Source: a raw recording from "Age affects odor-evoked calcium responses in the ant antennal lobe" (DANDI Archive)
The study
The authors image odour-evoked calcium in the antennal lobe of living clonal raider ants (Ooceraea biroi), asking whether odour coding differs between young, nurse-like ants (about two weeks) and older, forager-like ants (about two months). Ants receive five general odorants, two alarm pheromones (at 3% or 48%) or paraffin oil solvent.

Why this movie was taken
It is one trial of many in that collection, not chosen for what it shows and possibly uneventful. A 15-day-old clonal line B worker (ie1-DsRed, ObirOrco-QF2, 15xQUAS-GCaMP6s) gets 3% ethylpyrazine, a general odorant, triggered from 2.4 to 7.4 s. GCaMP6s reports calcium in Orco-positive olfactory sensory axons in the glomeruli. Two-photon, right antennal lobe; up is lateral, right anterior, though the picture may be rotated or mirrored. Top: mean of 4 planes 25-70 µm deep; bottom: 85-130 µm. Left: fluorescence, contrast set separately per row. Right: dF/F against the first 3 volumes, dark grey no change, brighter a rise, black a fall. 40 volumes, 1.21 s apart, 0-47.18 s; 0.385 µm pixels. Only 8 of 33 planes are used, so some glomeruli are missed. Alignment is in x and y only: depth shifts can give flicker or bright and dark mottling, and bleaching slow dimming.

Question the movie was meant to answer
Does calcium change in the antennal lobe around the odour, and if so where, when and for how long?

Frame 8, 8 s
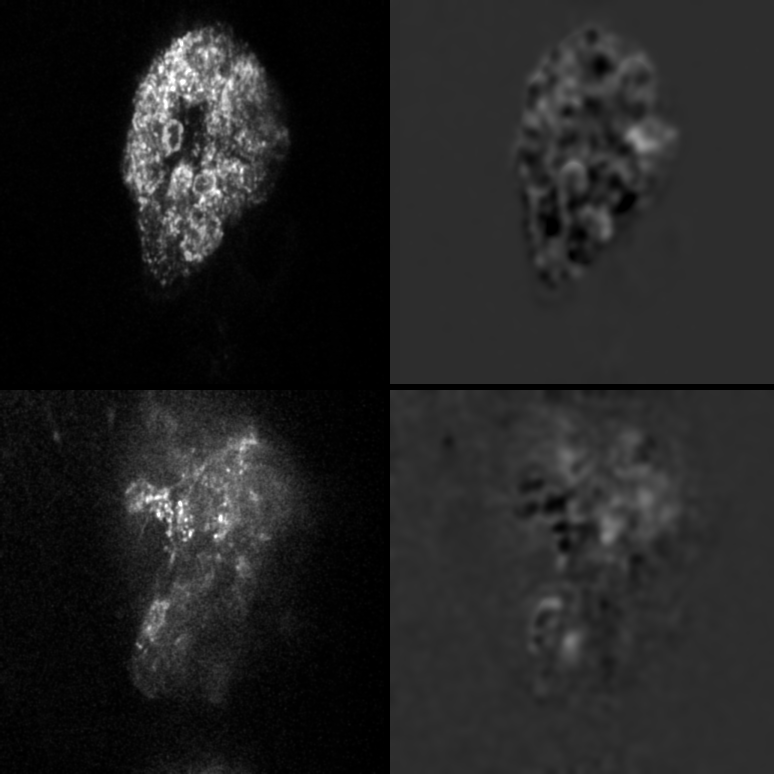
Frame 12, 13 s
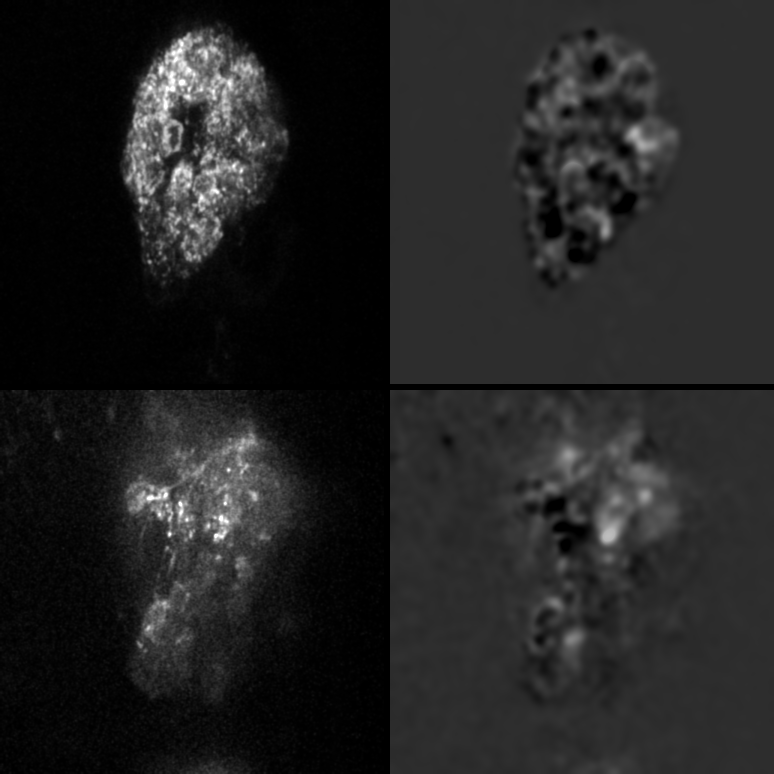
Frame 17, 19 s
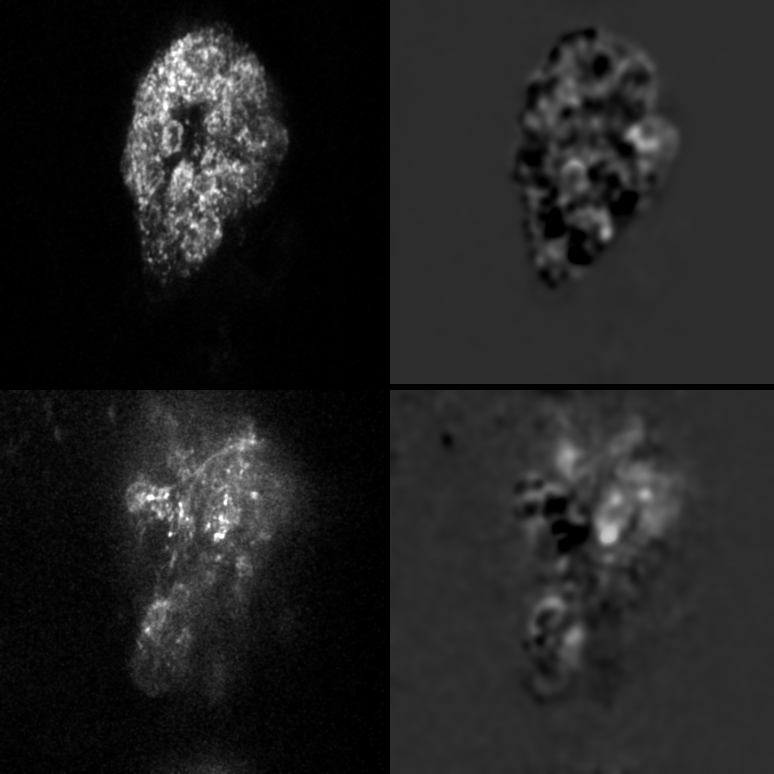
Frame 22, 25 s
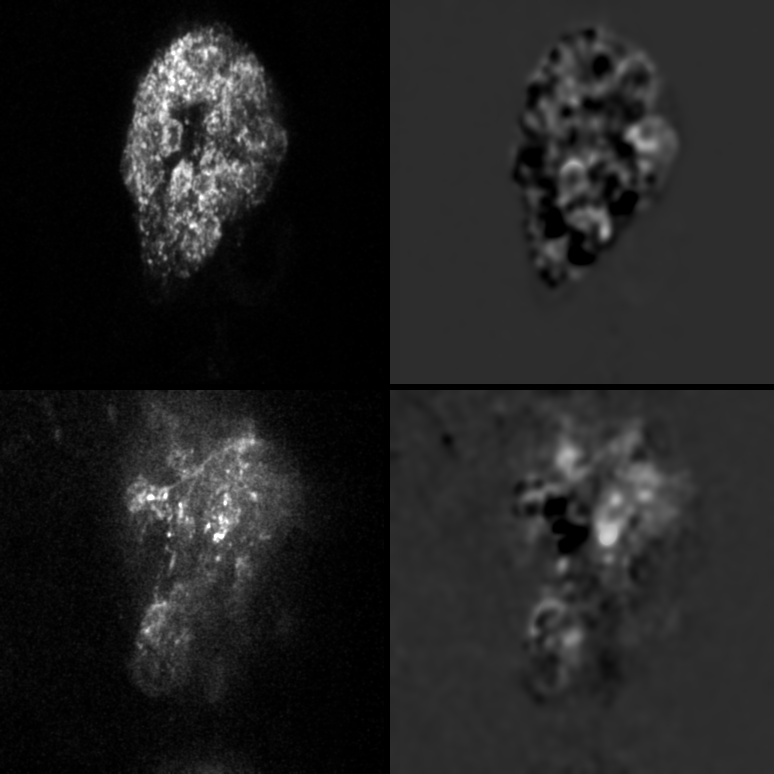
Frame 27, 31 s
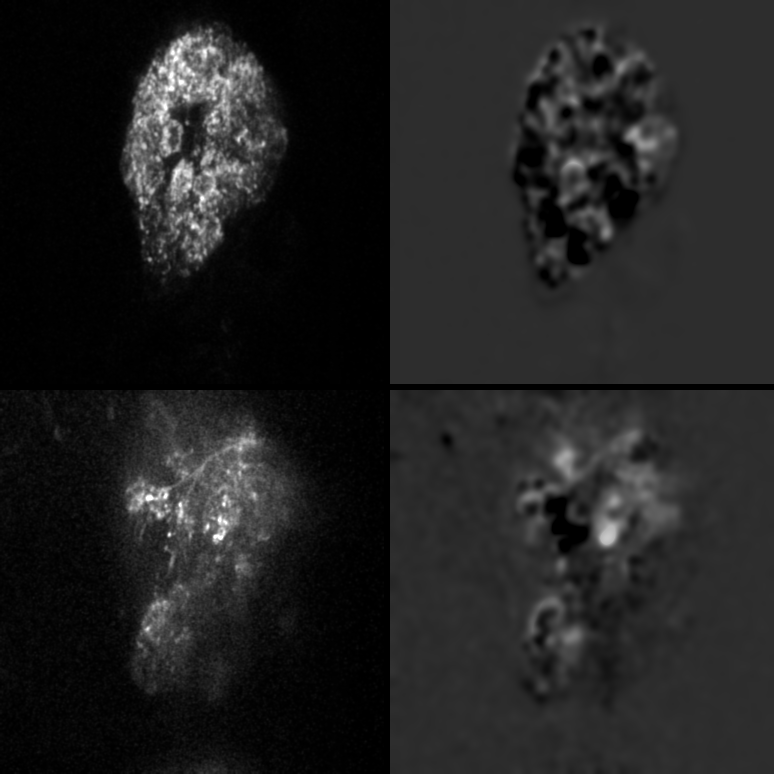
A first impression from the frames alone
Sensory-axon calcium starts about 2.4 s after the trigger and is still raised almost 40 s after a 5 s odour pulse. Seen: a compact patch with no matching dark partner brightens from about 5 s, levels off by about 10 s, holds to about 25 s and is still clearly raised at 47 s. Recorded in the notes: it recurs in this ant's second ethylpyrazine trial and not with ethanol. Established: GCaMP6s usually decays within seconds, so indicator kinetics alone are a poor explanation. Inference: lingering odour in the air line or sensillum, prolonged receptor firing, or slow calcium removal from terminals could each sustain it. Prolonged input would matter for how the ant codes odour offset.

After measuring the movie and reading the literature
Smell signal in ant brain outlasts odour pulse
In one ant given a five-second puff of ethylpyrazine, the calcium signal in one small smell-processing spot stayed raised for over half a minute in both of two trials, but the brain also shifted in depth, which inflates the signal in the first movie, and lingering odour or a known kind of long receptor response could explain it.

Three tests that this claim needs could not be run: depth alignment of all 33 planes, a solvent trial and an odour measurement. The cause is therefore open, and the size is approximate.

What is seen: a patch the size of a glomerulus at the anterior edge of the antennal lobe brightens after the ethylpyrazine trigger and stays bright. In linearised intensity it is clearly up at 4.8 s, peaks at about +60% near 10 s and is still about +40% at 45 s, while the rest of the lobe changes by a few percent. It declines slowly rather than holding.

The slab averages four planes, and the brain shifts in depth, so averaging could have made part of this. Lobe texture drifts from baseline over the first 20 s, the patch's own texture changes, its trace correlates 0.61 with the mottling, and about 1-2% of random lobe squares brighten as much. Two frames at 2.4-3.6 s already show the plateau's texture before the main rise; against them the rise is +42% at peak and +31% at the end. Against texture-matched ethanol frames it is +29% and +18%. So roughly 40 to 75% of the displayed late signal survives.

It recurs in 3 of 5 ethylpyrazine movies, from 2 of 4 ants. In this ant's second trial the same spot rises by 43%, with a raw half-decay at 29 s; frames at 36-39 s that best match baseline texture give about +30%, but its last seconds are within the lobe's extremes. In an older ant at 48%, one anterior glomerulus nearly triples, reaches 90% at 13.3 s and is still up by about 150% at 47 s, with fairly stable depth and some clipping. Two other young ants at 3% give no clear response in drifting movies. Ethanol gives this ant's spot a weak rise, gone by 12 s, a limited control because depth jumped too.

The cause is untested. Odour may linger in the line or on the antenna; the older ant's late climb fits, the young ant's earlier peaks do not. Receptors may switch off slowly: the nearest paper opened, PMC4735300, shows fly neurons firing for minutes after a 0.5 s pulse and likens this to pyrazine ligands of two other receptors. Terminals may hold calcium through stores: fly terminals respond for 40-90 s to 5 s odours (PMC3226658).

The source paper plots time courses for six glomeruli that ethylpyrazine does not activate and remarks on slow decline only for 3-hexanone. Its supplementary figures could not be viewed. What is left as new is an ant example of a known kind, interesting only if the odour is shown to be gone.

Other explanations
1. Depth shift alone makes the sustained part, about 12%. For: strong mottling, low patch texture correlation and the 0.61 correlation with mottling in the main movie; within the ethanol trial the patch/lobe ratio moves from 0.63 to 0.71 by frame 3, before odour should act. The slab is a mean of 4 planes 15 µm apart, so this cannot be undone here. Against: the repeat trial, depth-matched frames, the older ant.
2. Slow calcium removal or store release in the terminals, about 15%. For: Drosophila ORN terminals give odour-specific responses of about 40-90 s to 5 s odour, partly store-dependent (PMC3226658). Against, weakly: the ethanol rise was already falling at 9.7-10.9 s, before the depth jump at frame 11, and was gone by 12 s; but part of that rise may itself be depth, and stores may not have been engaged.
3. GCaMP6s decay alone, under 5%: it is usually seconds (established knowledge); the ethanol control supports this only weakly.
4. Bleaching or display scaling, under 2%: bleaching lowers signal; the result holds in linearised intensity.
5. Slow brightening unrelated to odour, about 5%: not seen after ethanol in this ant; no solvent trial was available.

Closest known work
PMC4735300 (opened), nearest opened: Drosophila Or42b neurons fire for minutes after a 0.5 s pulse of certain esters while other activators end in 2-6 s; it says this resembles pyrazine ligands of Or33a and Or59b, citing Montague 2011. Same: brief pulse, long receptor-neuron response, odorant dependence, pyrazines. Differs: fly, spikes, identified receptors. Left as new: a possible ant case in axonal calcium, cause unknown.
PMC3116233 (Montague 2011, 'some supersustained'; tried, not in the open collection): known here only by title and that citation; likely the nearest chemically.
PMC3226658 (opened): 5 s odours give about 40-90 s calcium responses in fly ORN axon terminals. Same: compartment, pulse length, duration. Differs: aequorin, fly, other odours.
PMC5960692 (opened): a median 27% of fly ORN axon responses are 'prolonged'; positive responses in most glomeruli reach baseline within the 20 s recorded; PID-checked pulses. Differs: shorter.
PMC6581506 (opened): fly ORN axonal calcium stays up during long odour. Differs: odour still present.
PMC11265976 (opened): the source; slower 3-hexanone decline in PGb of old ants. Differs: odorant and glomerulus.
PMC3121771 (keyword look only): ant antennal lobe imaging, no match. PMC2841603 (ant imaging): seen in search only.

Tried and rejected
Residual x-y drift (at most 0.2 px), saturation in the main movie, display gamma (linearised) and bleaching (wrong sign) do not explain it. Matching the repeat trial to the main movie in depth failed (correlation at most 0.7), so I matched frames within the repeat. The exponential-plus-offset fit did not converge usefully. The first reader's 'not with ethanol' is not quite right: a weak, brief rise is there, perhaps partly depth. The deeper-slab bright patch at (217, 140) follows the slow depth drift and never decays (last/peak 0.99), so I did not count it; a second deeper site at (182, 251) rises in both trials of this ant but under lobe-wide drift. Hart 2023 could not be opened (guessed id).

